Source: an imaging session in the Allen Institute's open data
# Cells that answer a picture after it has gone, in the visual cortex of a running mouse

In this patch of mouse primary visual cortex, half of the neurons that reliably preferred a picture responded little or not at all while it was on the screen. They responded in the grey gap that followed. Ten cells became active during a quarter-second flash, and ten others mainly after it ended. The slowest peaked half a second after its picture had vanished, just as the next flash was due.

Both groups signalled which picture had been shown, but they treated repetition differently. The early cells responded most when the picture had just changed. Several late cells responded most to repeats, and did so strongly only while the mouse kept running. This mouse ran hard and braked to lick at changes, so the late cells' dependence on running resembles a memory building up over repeats. Much of that impression disappears once the animal's movements are taken into account.

## The circuit and the experiment

The neurons are excitatory cells of layer 2/3, 175 µm below the surface. Cells in this layer receive input from layer 4 and from each other, are restrained by several kinds of inhibitory interneuron, and send their output to deeper layers and higher visual areas. Here they made the calcium indicator GCaMP6f and were imaged 31 times a second for 75 minutes. A brief rise in fluorescence, called a transient, mostly reflects a burst of spikes. Single spikes often go unseen.

The field measured about 350 by 400 µm and yielded 43 active profiles. Four looked like dendrites and one overlapped a neighbour. The remaining 38 are treated here as cells. Around them lies the neuropil, a mesh of axons and dendrites whose glow gives a pooled measure of local activity. It began to brighten about 65 ms after each image appeared and stayed flat when an image was left out, as expected of a correctly timed visual response.

The mouse, a five-month-old male, watched one of eight natural images flash for 250 ms, with 500 ms of grey between flashes. It earned water by licking within 750 ms when the image changed, and a premature lick postponed the change. Occasionally a flash was omitted. It had met these images in four earlier sessions, so they were recently learned. The hour of task was flanked by five-minute grey periods and followed by ten showings of a short film.

The mouse caught 141 of 216 changes (65%) and licked on 9 of 30 sham changes (30%). It ran for 88% of the task, and its median speed was 37 cm/s. All measurements below come from this one session.

## 1. Flash cells and gap cells divide the cycle between them

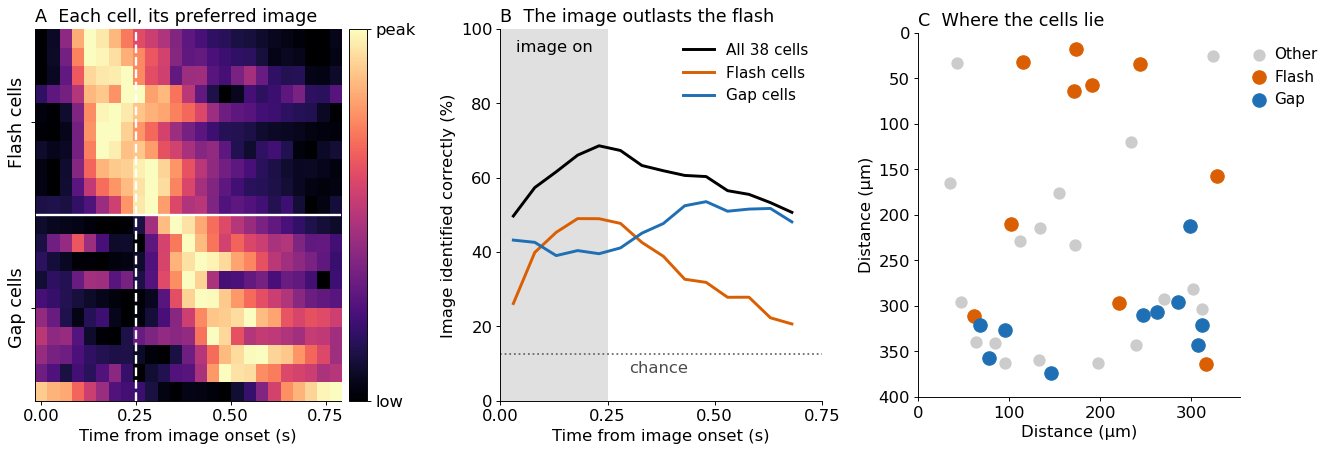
*A: average responses, one row per cell, each scaled to its own peak; the dashed line marks the end of the image. B: how well activity identifies the image on its fifth to tenth showing. C: cell positions. Grey bands in all figures mark images on the screen.*

Twenty of the 38 cells preferred the same image in two independent halves of the trials, although the weakest brightened by only 1 to 2% on average. Their tuning was narrow. In 17 of them no second image reached half the best response, and the runner-up typically reached 15%.

Ten, which I call flash cells, were halfway to their peak 71 to 188 ms after the image appeared, with a median of 109 ms. The other ten, the gap cells, reached that point at 294 to 601 ms, with a median of 362 ms. Two weak gap cells also responded during the flash. Each cell kept its own delay, usually to within 20 ms between halves of the trials. The delays were the same when the mouse ran straight through a flash, so braking does not produce them.

Together the groups kept a repeated image represented throughout the cycle. On trials held out for testing, the population identified the image 66% of the time during the flash and 53% of the time late in the gap, 300 to 460 ms after it had gone. Chance is 12.5%. Late in the gap, the gap cells alone scored 52% and the flash cells 22%. Five strong gap cells supplied nearly all of this, and the group's preferences covered only four of the eight images.

The indicator's afterglow prolongs all these signals, but it cannot make a signal rise after the picture has ended. Counting only fresh rises in fluorescence, the population scored 44% during the flash, 39% in the first half of the gap and 25% late in it, when the flash cells were at chance. The picture's trace therefore outlasts the flash but fades.

The gap cells were also unevenly placed. All ten lay in the half of the field that held 27 of the 38 cells, on average 160 µm farther along it than the flash cells (p = 0.003 against shuffled positions). The neuropil there also had a stronger late response. This is only a hint of local organisation, since the two ends of the field may simply view different parts of the pictures.

Responses after image offset are known in this task (Garrett and colleagues, eLife, 2020). What stands out here is their share and their spread in time. The earliest gap cells, rising about 45 to 70 ms after the image ended, probably receive ordinary visual drive: when a dark patch returns to grey, that part of the screen brightens. The later ones may be rebounding from inhibition or receiving slow recurrent input. These are guesses. With only one flash duration, a response to the image's end cannot be told from a very late response to its start.

## 2. Flash cells report change, and half the gap cells seem to do the opposite

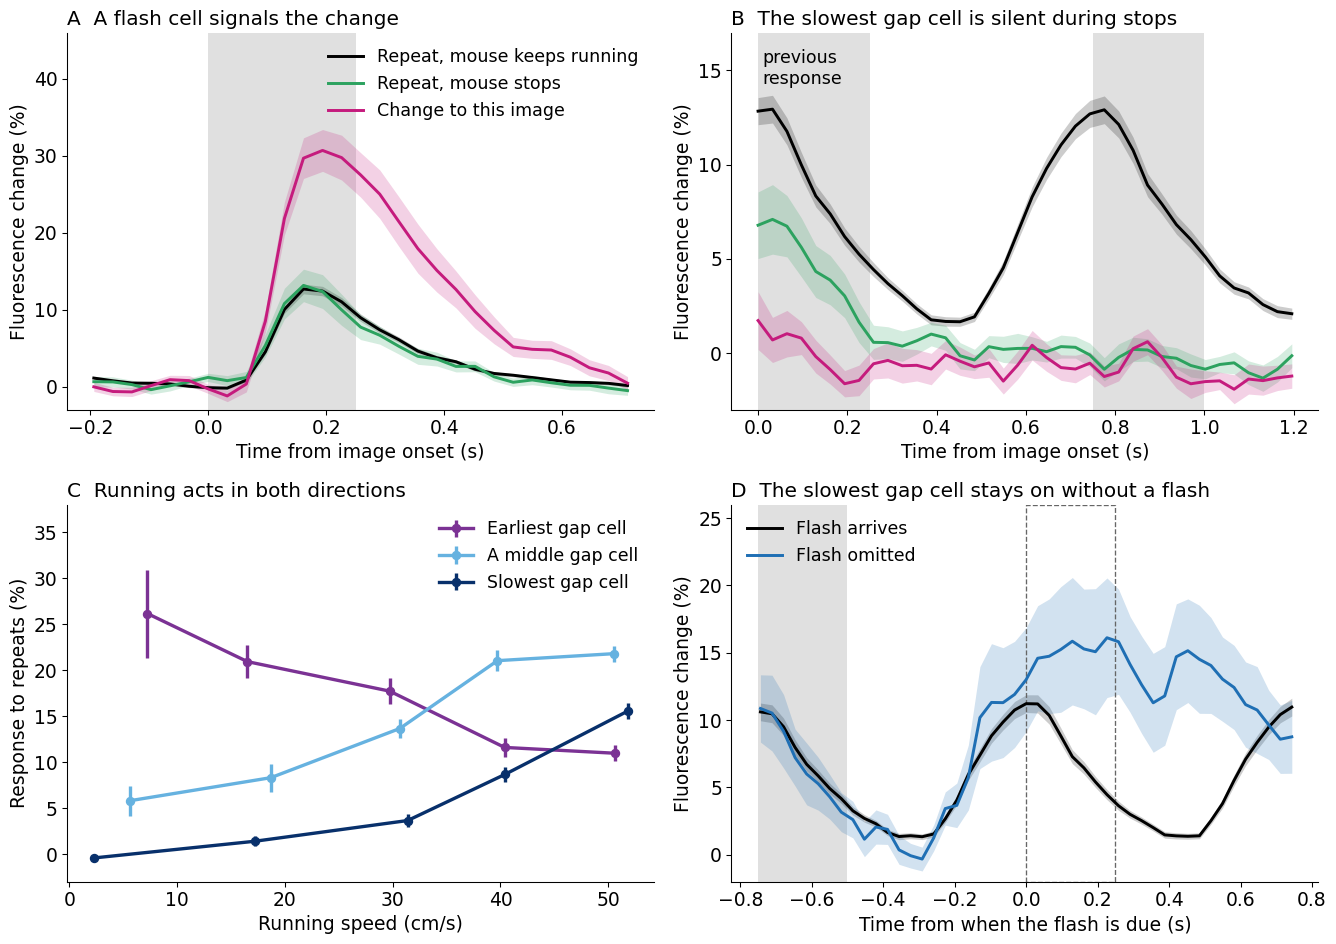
*A and B: two cells responding to their preferred images, with the same colour key. C: three gap cells at different running speeds. D: the slowest gap cell when a flash is left out. Bands and bars are standard errors.*

Nine of the ten flash cells responded most when their image first replaced another. By the fifth to tenth showing, the median flash cell gave 28% of its first response. The neuropil agreed, brightening by 1.55% for a change and 0.47% for a repeat. This difference was present within 200 ms, well before the usual lick, and it remained when changes were compared only with repeats on which the mouse also stopped.

This is the standard result for the task. A likely cause is depression of recently used synapses, which leaves the inputs for any other image fresh. A network model built on that principle reproduces both neural responses and the errors of mice (Hu and colleagues, PLoS Computational Biology, 2021).

Five gap cells went the other way, responding significantly more to later showings than to the first once the afterglow of the previous response is discounted. Only the earliest gap cell clearly preferred changes, and it answered them as strongly as any flash cell. Across all twenty cells, the later a cell responded in the cycle, the more it favoured repeats (rank correlation 0.78). Neurons that grow more responsive under continued stimulation do exist in this layer (Heintz and colleagues, Nature Communications, 2022), and it would be easy to count these cells among them.

## 3. Much of the apparent build-up follows running

The mouse came to a near halt after 89% of changes. A gap cell's first response to a new image therefore almost always fell during a stop, and its later responses during a run. The animal's mistakes separate the two influences, because it also stopped on 280 ordinary repeats, nearly always to lick.

The slowest gap cell brightened by 11% after repeats of its image when the mouse ran on. After the 40 repeats on which the mouse stopped, it brightened by 0.1%. It was as silent then as after a real change. When stops were compared with stops, only one of the five cells that had seemed to build up kept a preference for repeats, and a weak one. These comparisons rest on a few dozen trials per cell, so some true build-up may remain. The gap cells' late signal identified the picture only about 30% of the time during stops, as it did after changes.

Running did not turn all cells up together. Four gap cells responded more at higher speeds and one clearly less, after allowing for pupil size, eye position and sideways brain movement. One rose from a 6% response below 10 cm/s to 20% above 30 cm/s. The earliest gap cell fell from 26% to 12% over the same range, although it lay only 16 µm from the slowest one. About half of that fall may be adaptation, because slow running often came just after a change. Just two flash cells showed a dependable effect of speed, one in each direction. That contrast is partly a matter of timing, since flash cells respond before the mouse has finished braking.

Other work shows that locomotion changes the activity of several classes of interneuron, with effects that depend on the stimulus (Dipoppa and colleagues, Neuron, 2018). My guess is that the late, weak drive to some gap cells reaches threshold only with the added excitation or reduced inhibition of running. An equally good possibility is that stopping to lick actively suppresses them. Stopping and licking were too tightly linked to separate, and small shifts of focus during braking cannot be wholly excluded.

## 4. The next flash shuts the slowest cell off

The slowest gap cell began to rise about 250 ms after its image ended and normally declined as soon as the next flash arrived. When that flash was omitted and the mouse was running, it stayed on. Between 250 and 500 ms after the missing flash was due, it averaged 14% above rest, against 2% when the flash came. It produced a clear transient on 11 of 20 such omissions. Omissions of the other seven images left it at about 1%.

This could be read as a prediction of one particular picture. A simpler account fits as well: the end of the preferred image releases a slow response, and the next visual input cuts it short. The cell also fell to 3% when a different image arrived, but the mouse stopped on 25 of those 28 changes, which alone could have silenced it.

Only one of the 38 cells, a weak gap cell, clearly responded to omissions in general. It placed 15 of its 102 task transients in omissions, which made up 3.5% of the cycles. The one overlapping profile did so more strongly, with 19 of 51. Both were also active during the long grey screens, so they may simply favour prolonged grey. Activity that ramps up between flashes and through omissions is typical of VIP interneurons viewing familiar images, and is rare in excitatory cells (Garrett and colleagues, 2020). Those interneurons release excitatory cells from inhibition and could help sustain the slow cell, but they were not recorded here.

## 5. False licks are not preceded by a false change signal in this patch

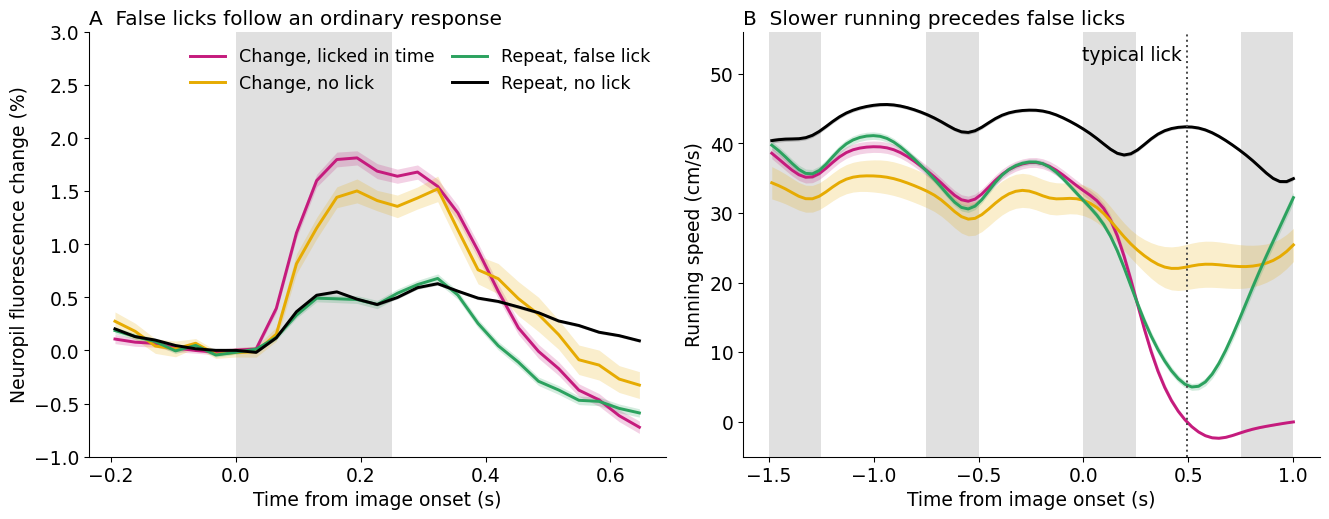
*A: the pooled local response, sorted by what was shown and what the mouse did. B: running speed on the same trials.*

The lick was a late sign of the decision. On successful trials the mouse had halved its speed by 250 ms after the change, and its tongue arrived at about 500 ms. Most gap cells therefore responded after the animal was already braking and could not have triggered that response. Many misses were merely slow: on 37 of 75, the mouse licked after the deadline but within 1.5 s.

The early neuropil response, 100 to 200 ms after the change, was the same for timely licks (1.58%) and late licks (1.57%). It was somewhat smaller when no lick followed (1.23%; p = 0.02 with image identity held equal), although misses as a whole did not differ reliably from hits. The cells showed a similar trend that fell short of significance. Even these unanswered changes evoked more than twice the response to a repeat, so the cortex had registered them.

If false licks arose from chance surges in this pooled signal, they should follow unusually large responses. They did not. The response was 0.45% before 243 false licks and 0.48% on repeats that drew no lick. What differed was the animal's state. Its chance of a false lick rose from about 3% per flash shortly after a previous lick to about 25% some four to six seconds later. Before the flash even appeared, it was running at 35 cm/s instead of 44. It slowed as it waited, before real changes too, and at equal waiting times the difference was only 5 cm/s. My guess is that these errors came from a timed readiness to respond, arising outside this patch.

Omissions exposed another kind of error, also reported by Hu and colleagues. The mouse licked during none of 90 omissions that found it running and not recently licking. Yet it licked to 46% of the unchanged images that followed an omission, where its timing alone predicted 11%. The neuropil response to those images had partly recovered, to 0.78%. That fits the idea that rested synapses make an old picture look new. Against a simple version of that idea, the size of the recovered response did not predict which of those flashes drew a lick.

## 6. A few cells produce most of the transients

The median cell produced about 30 clear transients in the whole hour, where a clear transient is one exceeding five times the noise. A typical one lasted 0.29 s at half its height. Four cells supplied 52% of the 3,060 transients in the task. On 52% of flashes none of the 38 cells produced one, and even a change recruited only 1.2 cells on average. During the opening five minutes of grey, 28 cells had none at all. Cells that never fired would not have been detected, so the tissue as a whole is probably quieter still.

Quiet cells were not necessarily unresponsive. Three cells that each gave only one or two transients in the entire task were among the six that responded most repeatably to the film. The likely explanation is a high threshold combined with narrow tuning, so that eight pictures miss what many cells need. A slow shift of focus could also have favoured these cells late in the session.

## 7. A probable dendrite responds in nearly all-or-none fashion

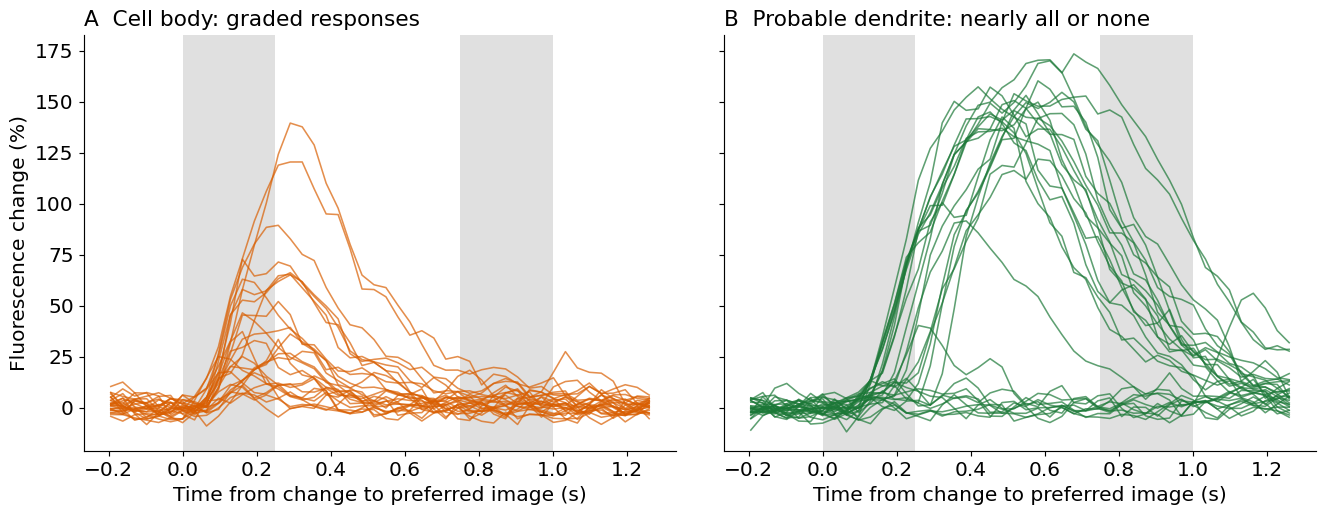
*Every change to the preferred image, one line per trial, for a flash cell and for a thin profile that is probably a dendrite.*

Cell bodies gave graded responses, with many small transients and a few large ones. One thin, bright profile behaved differently. Of 28 changes to its preferred image, 17 evoked a large event of nearly fixed size, a rise of 145% with a standard deviation of 12 percentage points. Nine evoked nothing detectable and only two fell in between. The same large event followed just 13 of 450 repeats of that image, and occurred about a dozen times with other pictures.

These events lasted 0.56 s at half height, compared with 0.33 s for the largest transients in cell bodies. They occurred on missed changes as well as rewarded ones, so they did not depend on water.

The profile may be the ascending dendrite of a deeper pyramidal neuron passing through the imaged plane. In layer 5 neurons, bursts at the cell body or strong input to the dendritic tuft can produce widespread dendritic calcium signals (Francioni and colleagues, eLife, 2019). Such a regenerative event would convert a graded change signal into a yes-or-no answer. The parent cell was not seen, however, and saturation of the indicator may add to the uniform size.

## What remains open

Responses were not constant over the hour. Eight of the twenty selective cells weakened and two strengthened. One fell to an eighth of its early response, while the neuropil's response to changes fell by only about a fifth. Habituation to recently learned images would be a natural explanation. But the tissue slid about 20 µm sideways and the resting brightness of individual cells changed by up to a third, which suggests that the focus moved too. The fading cannot safely be credited to learning. The differences in timing, repetition and running described above play out within seconds and are not explained by such slow drift.

The larger question is whether the gap cells are of any use to the mouse. They carry a fading trace of the last picture towards the next, which a comparison between successive pictures could use. Yet they covered only half of the images here, and several weakened whenever the animal stopped. Varying the lengths of the flash and the gap would show whether they track the expected next image or simply echo the last one.

